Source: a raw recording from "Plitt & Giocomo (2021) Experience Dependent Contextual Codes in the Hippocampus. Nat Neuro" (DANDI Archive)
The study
Head-fixed mice run along virtual linear tracks whose appearance is blended between two extremes (morph 0 and 1), while hippocampal CA1 neurons are imaged through an implanted cannula. Rare-morph mice trained largely on the extremes; frequent-morph mice saw all morphs equally often. The study asks how prior experience shapes the way CA1 represents position and context.

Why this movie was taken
It is one of many sessions collected to compare these groups; the excerpt was not chosen for its content and may be uneventful. Awake male frequent-morph mouse F2 (CaMKII-cre hemizygous), CA1 pyramidal cell layer, GCaMP6f in excitatory neurons (AAV1-CAG-FLEX; brighter when calcium rises). Left: fluorescence. Right: same field, rise above each pixel's clip median divided by local noise; active cells are bright spots, fine speckle is noise. 140 frames, 0-44.95 s, about 0.32 s apart (5 raw frames averaged, 2x2 binned, rigidly aligned, smoothed over neighbouring frames, so fast events are blurred). Scale not recorded. Lap 71 (morph 1) 2.8-21.3 s; lap 72 (morph 0.75) from 32.5 s past the end; reward 42.4 s (298 cm); licking 41.3-45.0 s. Mean speed is near 5 cm/s at 14-16 s and 0 at 42-44 s.

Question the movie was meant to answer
Which cells in the field become active, when, and does activity differ with track position, running, between-lap periods or reward?

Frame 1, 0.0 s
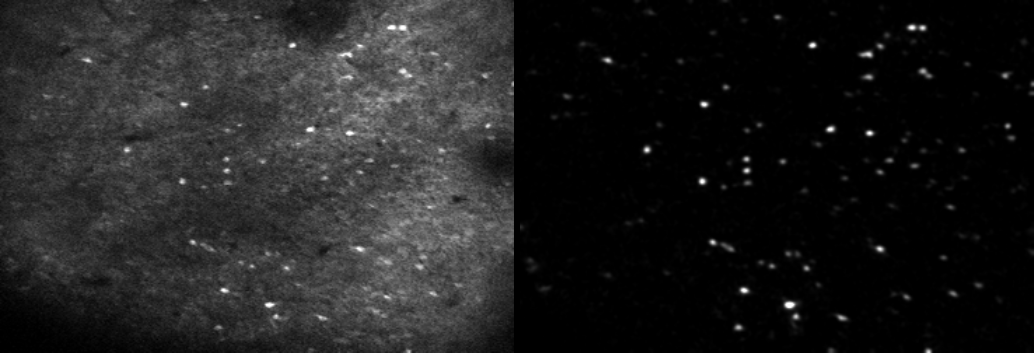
CA1 pyramidal cells form a thin, densely packed sheet of somata that receives CA3 and entorhinal input and sits among inhibitory interneurons, which hold most of its cells silent at any moment. In a running mouse, place cells typically fire in bursts at particular track positions, and many change where or whether they fire when the context changes. Each burst admits calcium through voltage-gated channels, and GCaMP6f brightens within a fraction of a second, then dims over several hundred milliseconds, so fluorescence is a delayed, smoothed report of spiking. Only Cre-expressing excitatory cells report; interneurons are unlabelled. The question is whether cells active on the morph 1 track differ from those on morph 0.75, and how running, pauses and reward alter recruitment.

The mouse is now between laps, before lap 71 begins, yet the layer is not quiet: about 35 scattered compact spots, probably somata, stand above their own baselines at once, while most of the sheet stays dim. A short streak among them may be a dendrite or adjoining cells. The animal is moving, at about 14 cm/s on average over these two seconds, so ongoing running-related firing, or calcium lingering from the preceding lap's end, is likelier than an offline event such as a sharp-wave ripple, which mainly accompanies immobility. One frame without electrophysiology cannot settle it.

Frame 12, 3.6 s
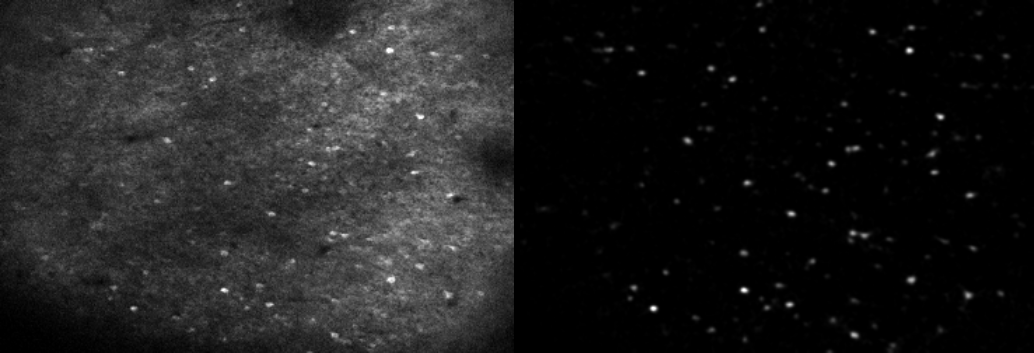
CA1 is handing activity from one sparse set of pyramidal cells to another, rather than the whole layer rising or falling together. Many cells lit at the start dim over one to two seconds, including the soma-like spot and its adjoining streak, which fade in parallel as one cell with its process or co-active neighbours would. Meanwhile others switch on at different times: in a column of three neighbours, the lowest brightens by 0.6-1.3 s as the upper two fade, another cell appears near the lower edge at 1.9 s and stays bright, and more join by 3.6 s.

These staggered onsets, in a mouse averaging 14-24 cm/s, weaken a single synchronous event as an explanation for the interval. Turnover starts before lap 71 does at 2.8 s and shows no surge at that moment, so track entry alone does not drive it. About a dozen cells do come on together at 3.6 s, twice the usual number, so a slightly delayed response to the new scene remains possible. A few cells glow throughout, probably from repeated bursts or slow calcium clearance. Place tuning cannot be judged from one pass.

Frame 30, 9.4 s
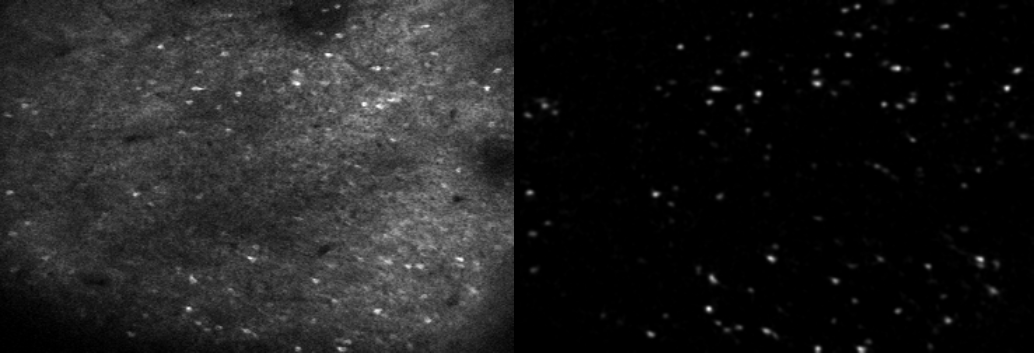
As the mouse traverses the morph 1 track, CA1 keeps passing activity between sparse sets of pyramidal cells, and almost none of the brightest cells at 3.6 s still stand out at 9.4 s. Onsets are staggered: in the lower right of the field, two cells brighten by 4.5 s, others nearby at 5.5 s (one peaking at 6.5 s), another abruptly by 7.4 s, and a fresh cluster by 9.4 s. Close neighbours often light at different times, as expected from other CA1 work, where place fields show little anatomical order.

Rises take about a second or less, while several cells fade over two to four seconds. That is longer than GCaMP6f needs to decay after a brief burst, so these cells probably fired repeatedly, as during passage through a place field. A faint curved line leading toward one newly bright cell at 9.4 s may be its dendrite. The succession resembles a place-cell sequence, but elapsed time or speed could also order it, so later laps must test repetition.

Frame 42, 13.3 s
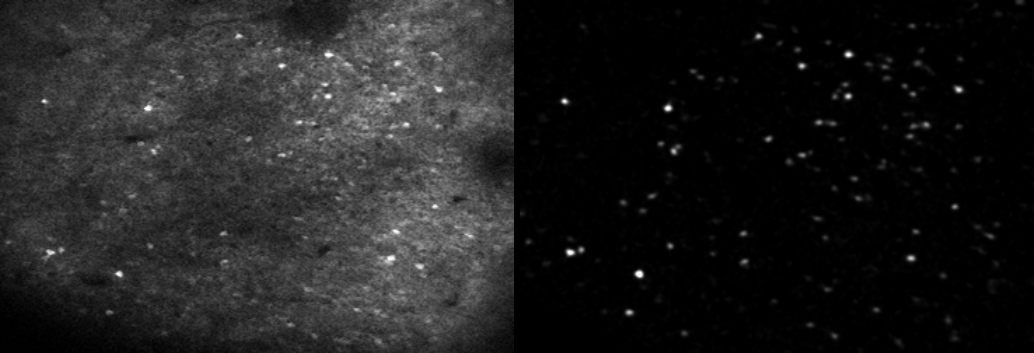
CA1 keeps replacing its active set as the mouse continues along the morph 1 track, while most of the sheet stays dim. Three touching cells near mid-field light together by 12.0 s, but the peak moves from one outer cell to the middle one by 12.6 s, and all are dimmer by 13.3 s. Unequal time courses suggest separate spike trains, not one shared signal. Elsewhere, one cell appears by 12.0 s and stays bright through 13.3 s, probably by repeated firing, while two cells farther along that side join at 12.6-13.3 s.

One cell near the upper dark gap is active at 9.4 s, fades by 10.7 s and returns strongly at 12.6 s. It may have two place fields, or fire irregularly; one lap cannot decide.

A faint curved mid-field process visible at 9.4 s fades before a soma-like spot at its end peaks near 11.3 s, so this one is not simply a dendrite brightening with that soma.

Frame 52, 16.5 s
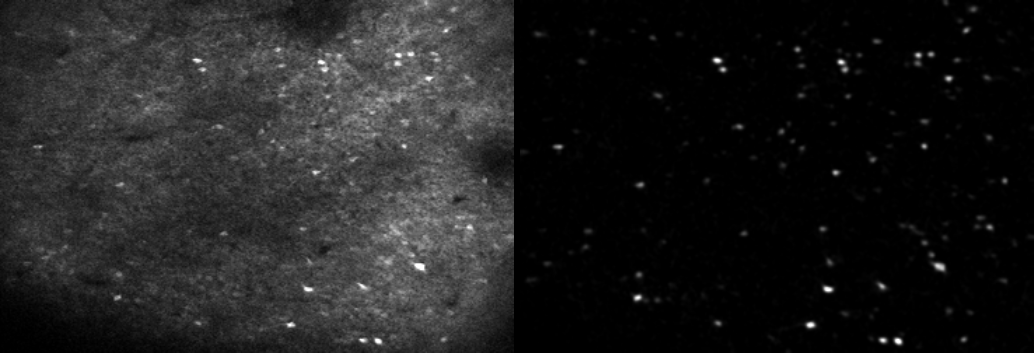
CA1 recruits a large scattered set of pyramidal cells as the mouse slows, then turnover nearly stalls until it picks up again. About 39 cells switch on between 13.6 and 14.2 s, twice the usual rate and the densest second of recruitment so far, replacing most of the cells bright at 13.3 s. Few recruits follow through 16.2 s, and active cells fall from about 47 to 24 by 15.6 s. Among those that stay lit, one of a pair at the bottom edge and a cell in the lower mid-field dip and brighten again, so they probably keep firing. A large lower-right soma, the field's brightest at rest, instead rises once at 13.6-14.6 s and scarcely dims, which fits slow calcium clearance better.

By 16.5 s new cells join: two touching cells left of the upper dark gap brighten, the brighter one for a second time since 14 s, and a neighbour joins an already active cell below the gap.

The mouse advances only about 2 cm between 14 and 16 s, so the stall favours progress along the track over elapsed time as what orders the sequence. In other work, place cells still fire inside their fields during immobility but several-fold less (PMC13400744), which fits both the lingering cells and the fading. The burst just before may mark the slowing itself, but this is one episode.

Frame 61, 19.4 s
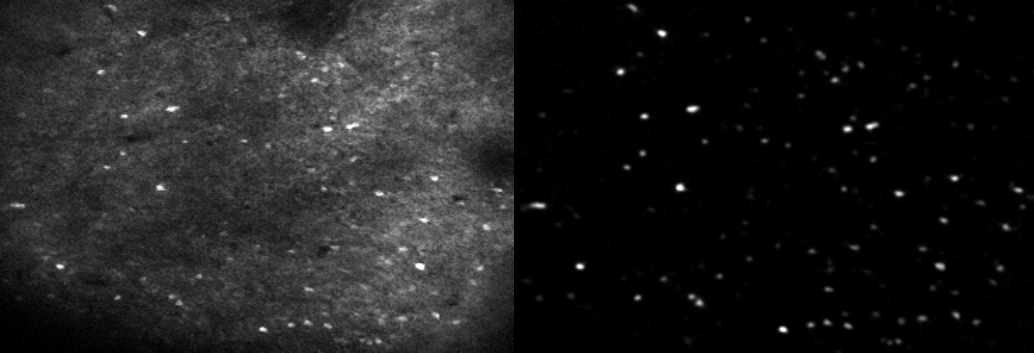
CA1 turnover speeds up again after the slow stretch, as the mouse nears the end of lap 71, and by 19.4 s a largely different set of pyramidal cells is active. The two touching cells left of the upper dark gap fade between 16.8 and 18.1 s. Others fire in staggered turns: one cell below them peaks at 16.8-17.5 s, a bottom-edge cell brightens from 17.5 s and strengthens by 18.1 s, and two well-separated left-side cells are strong by 18.4 s. Several more on the left join by 19.4 s. Two neighbours in the upper mid-field also rise in sequence, one by 18.4 s and the other about a second later.

Renewed recruitment fits progress through successive place fields, but running-related drive could also restore it; this lap cannot separate them.

The large lower-right soma fades steadily with no fresh rise, losing only about a fifth of its added fluorescence in the four seconds to 19.4 s, far slower than GCaMP6f clears after a burst in most cells here. Heavy indicator expression or poor calcium clearance is a likelier cause than repeated bursts.

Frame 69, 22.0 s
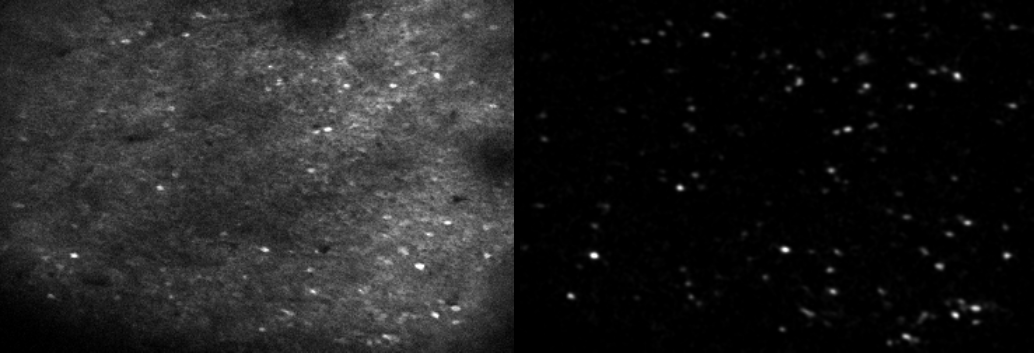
CA1 activity thins as lap 71 ends, while cells go on replacing one another with no abrupt surge or collapse at its close at 21.3 s. New cells appear at about two-thirds of the usual rate, and the number active falls from about 45 at 19.7-20.0 s to 30 at 21.7 s. Near the upper left, one cell fades from 20.4 s as its neighbour rises to a peak at 21.0 s, then that neighbour dims too. At lower left, one cell is strong by 20.4 s and a second, just above it, rises from 21.0 s and outshines it by 21.7 s.

Some recruits, including two nearby cells at lower right that rise from 20.7 s, precede the lap end and may have fields late on the track. A lower mid-field cell that is faint at 21.3 s and strong by 21.7-22.0 s straddles it. Because turnover spans the boundary, arrival at the track end is not its sole driver.

Of the long-lit mid-field pair, one has mostly faded by 22.0 s and the other is dimmer. The decline began before the lap ended, but the image also changes slightly near 22 s, perhaps from brain movement, so part of it may not be lower firing.

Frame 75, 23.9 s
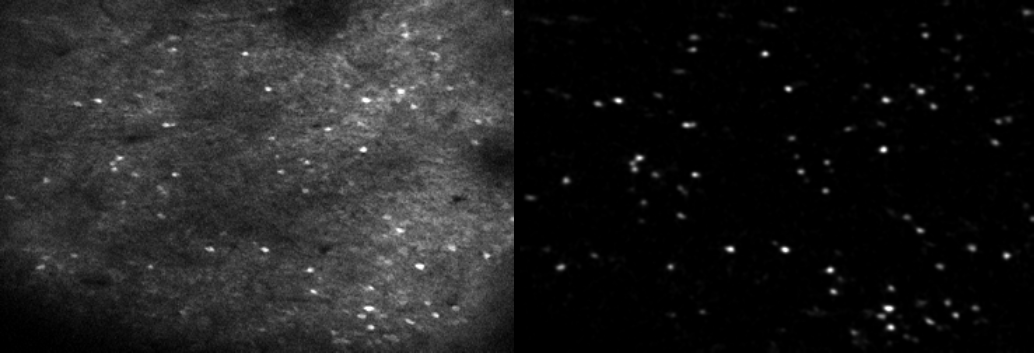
CA1 recruits a scattered cohort together soon after lap 71 ends, then adds further cells in turn. Faint rises at 22.3 s become strong by 22.6 s in well-separated cells: one in the right mid-field, a loose cluster left of it, a loose column in the left mid-field and several near the upper right. Older members fade gradually, including the lower-left cell, while the lower mid-field cell stays bright to 23.9 s.

Near-coincident onsets suggest a shared drive about a second after the lap boundary. The mouse is slowing, from about 22 to 13 cm/s on average, so altered movement or a scene change is a likelier trigger than an offline event, although a brief pause could hide within that average. About twenty cells starting within two-thirds of a second could also coincide by chance in so large a field. Many recruits stay bright for over a second, so one brief ripple burst is a poor explanation for the whole pattern.

Staggering then returns: a lower-right cell peaks near 23.3-23.6 s, another lower mid-field cell rises by 23.6 s, and new left and upper cells strengthen by 23.9 s. Sequential recruitment therefore continues off the track, weakening position alone as its source.

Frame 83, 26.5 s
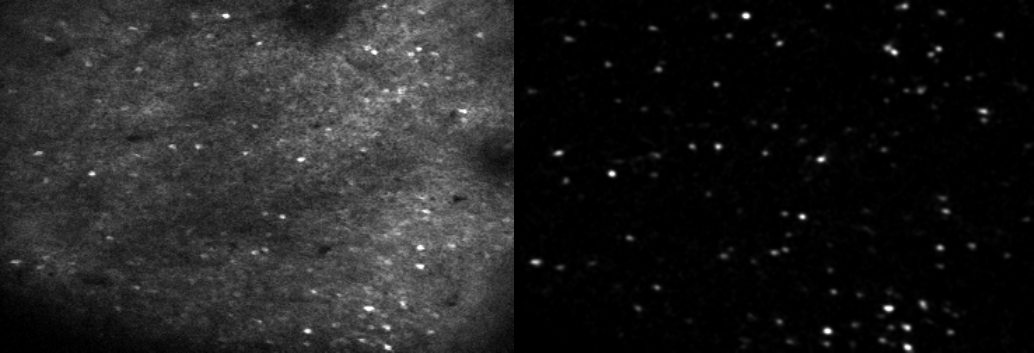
CA1 lets the cohort recruited after lap 71 fade and pauses its recruitment, then brings in a new scattered set, still between laps. Only a handful of cells switch on between 24.3 and 25.2 s. The cohort's right mid-field cell is strong to 24.3 s and nearly gone by 26.5 s. Three touching left mid-field cells peak around 24.3 s and are almost dark by 26.2 s. The lower mid-field cell lit since 21.7 s dims as its touching neighbour rises at 25.2 s, then both fade.

Recruitment then builds. A cell left of the upper dark gap is lit by 25.5 s, two at the bottom edge and one at left by 26.2 s, and about two dozen cells start at 26.2-26.5 s, including two strong ones in mid-field. On the left, one cell peaks at 25.2-25.5 s and a neighbour follows about a second later.

Replay in other work unfolds in roughly a hundred milliseconds, and the mouse is running at about 31 cm/s on average at 24-26 s, so an offline replay is a poor match. The new set arrives as mean speed falls to about 16 cm/s. Movement, between-lap scenery or elapsed time could each drive the turnover.

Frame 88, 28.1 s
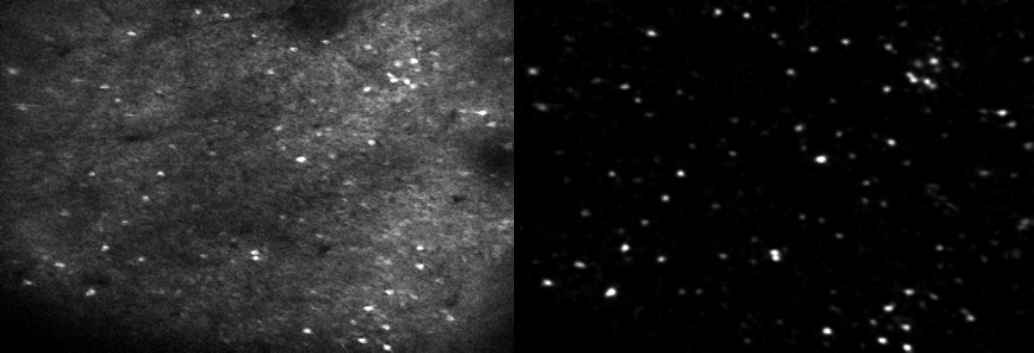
CA1 keeps adding scattered pyramidal cells, still more than four seconds before lap 72, while an older set fades one cell at a time, so the active population grows. About 40 cells switch on between 27.2 and 28.1 s, half as fast again as usual, and the number active climbs past 50. Between 27.5 and 27.8 s, well-separated cells strengthen nearly together: several at lower left, a touching pair in the lower mid-field and one at upper left. This resembles the cohort after lap 71, now without a lap boundary, so a change in movement or scenery, or an internal drive, could trigger such bouts. The mouse is moving at about 16 cm/s on average, which makes an offline event less likely. Brightness mostly lasts to 28.1 s.

In the upper right, a tight group of neighbours builds from faint signals at 27.2 s. Its lower members lead by 27.5 s and one just above peaks later, so this is staggered firing, not one shared flash. Shared input is possible, but so is chance in such a dense layer.

The mid-field cell bright at 26.5 s intensifies and stays lit, probably by repeated firing, while its neighbour peaks around 27.2-27.5 s and dims as another farther along rises.

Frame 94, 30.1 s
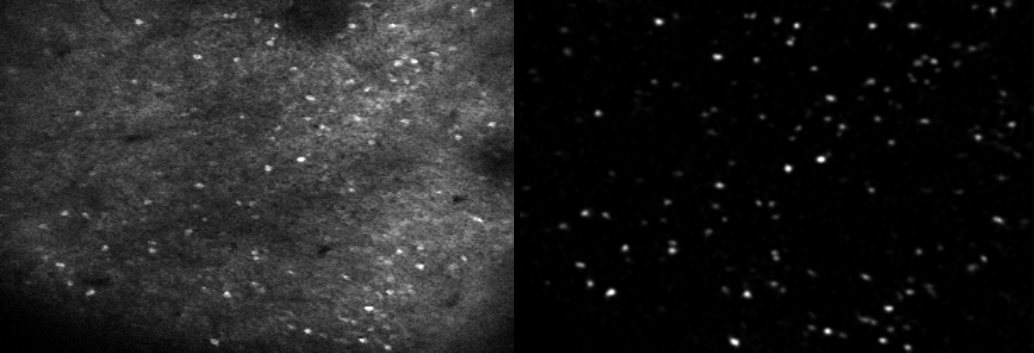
CA1 reaches its largest active population so far, about 59 cells at 29.1 s against a typical 35-40, because new pyramidal cells join faster than the second between-lap cohort decays. The mouse is still before lap 72 and running at about 31 cm/s, so neither the track nor rest is needed for broad recruitment. In the tight upper-right group, the lower members that lit first also fade first, and the upper ones remain visible longer at 30.1 s. That order supports staggered firing over a single shared flash.

Close neighbours again diverge. The long-lit mid-field cell stays strong until it dims slightly by 30.1 s, while a cell beside it rises from 29.1 s to a peak at 29.8 s. Just right of mid-field, one cell of a pair dims as its neighbour brightens by 29.1 s. A cell farther down rises within about 0.6 s and is mostly faded by 30.1 s, as expected after a short burst, unlike the mid-field cell, which probably keeps firing.

At 30.1 s several distant cells, two at upper left and two near the bottom edge, strengthen nearly together. This may be another bout of shared recruitment, but it is only just beginning.

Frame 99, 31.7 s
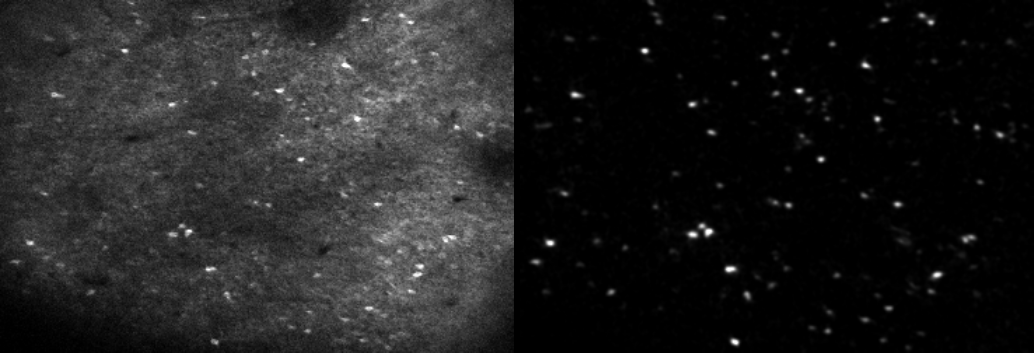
CA1 recruits another scattered set about a second before lap 72, while the possible bout at 30.1 s falls apart. Of its members, one upper-left cell is gone by 31.0 s and the other fades over the next second, and one bottom-edge cell fades slowly, but the other stays bright to 31.7 s, so they shared at most a brief onset. Overall, active cells drop from about 52 to the low forties.

The new set is faint at 31.0 s and strong by 31.4 s in well-separated cells: at upper left, at the left edge, in the lower mid-field and in the upper mid-field. Because this precedes the lap start, entering the track cannot trigger it. The mouse is running at about 39 cm/s, among its fastest, so an offline event is unlikely; between-lap scenery, movement or chance coincidence remain possible.

Within a tight lower-left trio, one cell rises from 30.4 s and stays bright, a second follows by 31.4 s and a third by 31.7 s. Such stepwise recruitment favours separate spike trains over one shared signal. The long-lit mid-field cell is dimming, probably as its repeated firing tapers.

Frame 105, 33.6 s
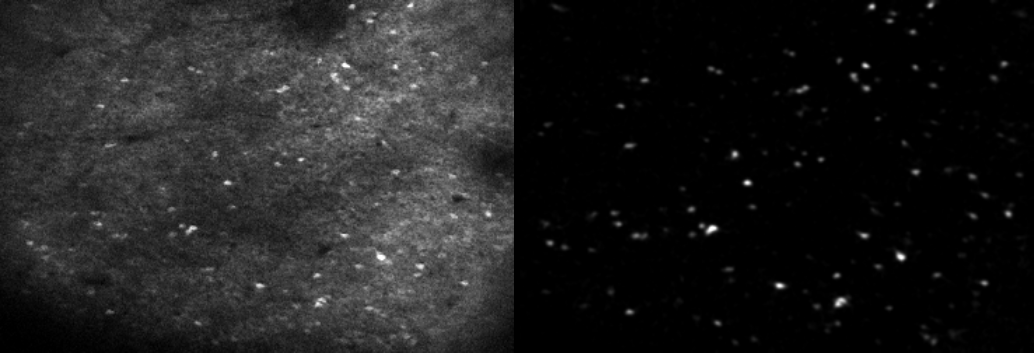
CA1 carries its cell-by-cell handover straight through the start of lap 72 at 32.5 s, with no layer-wide surge or reset as the morph 0.75 track begins. The pre-lap set dissolves at different rates: its upper-left cell falls by half between 32.0 and 32.7 s, the lower mid-field cell fades gradually to faint by 33.6 s, and a left-edge cell stays strong to about 33.0 s.

The tight lower-left trio also separates. Its left member fades first, the upper one holds to about 32.7 s before dimming, and the right one stays bright, seemingly joined by a touching neighbour from 32.3-32.7 s. This strengthens the case for independent spike trains.

Recruits arrive on both sides of the boundary: two mid-field cells are visible by 32.3 s, another strengthens from 33.0 s, and a lower mid-field cell and a touching group farther right brighten by 33.6 s. The later ones may have fields early on the track, but one entry cannot show place or morph tuning.

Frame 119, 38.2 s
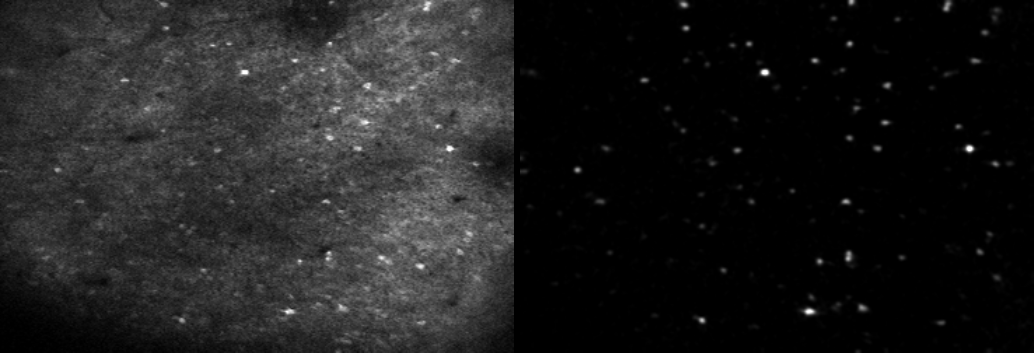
CA1 passes activity through several largely different sets of pyramidal cells as the mouse runs the first part of the morph 0.75 track, from about 39 cm at 34 s to 189 cm at 38 s. At this pace, near 37 cm/s, quick passage through successive place fields is a plausible cause, though elapsed time could give the same order. Only about 15 of the 113 cells active here were also active on lap 71. Of those, 12 fired on the matching stretch, where about five would be expected by chance, so a few fields may be shared while most cells did not repeat. Active cells decline from about 43 to 30.

The touching group at lower right peaks near 34.3 s and fades by 36.5 s. A mid-field cell dims as the neighbour touching it from below takes over by 35.2 s. Several upper mid-field cells follow by 35.9 s, then one turns on strongly between 36.5 and 37.5 s and stays bright. Cells near the bottom edge and the right-hand dark gap become strong only by 38.2 s.

The upper member of the lower-left trio, already faded, rises again at 35.6-36.2 s as its right neighbour dims. That suggests a second burst, perhaps a second field or irregular firing. Another mid-field cell stays lit for over two seconds, probably by repeated spiking.

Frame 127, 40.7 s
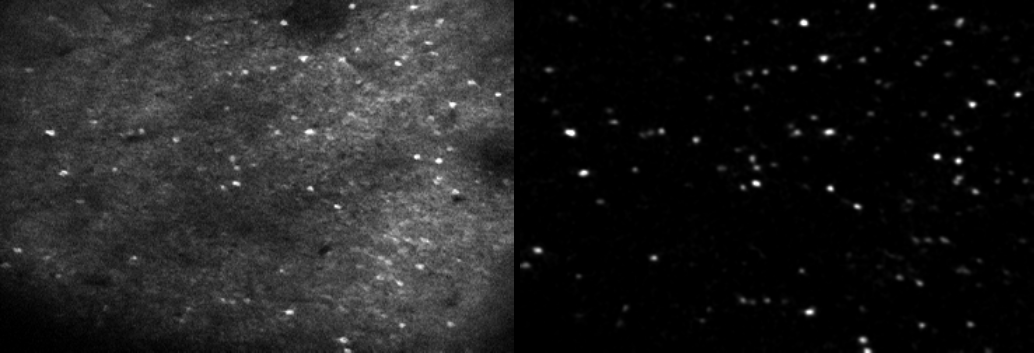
CA1 replaces most of its active set within 2.5 s as the mouse nears the lap 72 reward site, and the active population doubles, from about 24 cells at 38.5-39.1 s to 49 at 40.7 s. The rise comes partly in clusters. One small scattered group switches on between 38.5 and 39.1 s, and a larger one is strong by 40.4 s, including two left-side cells, with more joining by 40.7 s.

Close neighbours keep taking turns. Beside the right-hand dark gap, the cell bright at 38.2 s fades as its neighbour rises at 39.1 s and stays bright, and a third joins by 40.4 s. In mid-field, one cell fades from 39.8 s as a nearby one takes over. A bottom-edge cell outlasts these changes, probably by repeated firing.

This recruitment precedes both licking (41.3 s) and reward (42.4 s), so neither causes it. Fields crowd just before and after reward zones in other work (PMC12229899), so late-track place fields are likely, but the mouse is also beginning to slow, and anticipation or deceleration could contribute. Few of these cells, about 8 of 68, were active anywhere on lap 71, so a field held in common by both tracks explains little of it.

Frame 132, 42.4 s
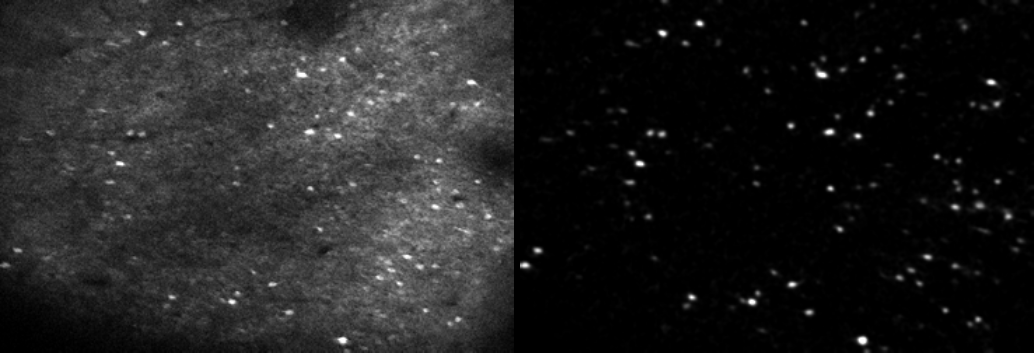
CA1 keeps a large active population and continues handing activity between pyramidal cells as the mouse slows to a stop at the lap 72 reward site. Active cells edge up from about 49 to 54, with no jump when licking begins at 41.3 s. The two bright left-side cells fade by about 41.4-41.7 s. A pair beside them turns on one member at a time, with one strong by 41.4 s and its partner about half a second later, and a cell below them is strong by 42.0 s. Below the upper dark gap, one cell fades as the neighbour just beneath it builds from 41.1 s.

Some recruits precede licking, including an upper-right cell that is strong by 41.1 s. Others come later: two upper-left cells strengthen at 42.0 and 42.4 s, and several near the right edge brighten by 42.4 s. Faint streaks at lower right may partly reflect brain movement as the animal brakes.

These late cells may have fields at the reward site, or may reflect licking, anticipation or stopping. Reward itself is too recent to judge. A mid-field cell and a bottom-edge cell stay bright throughout, probably by repeated firing.

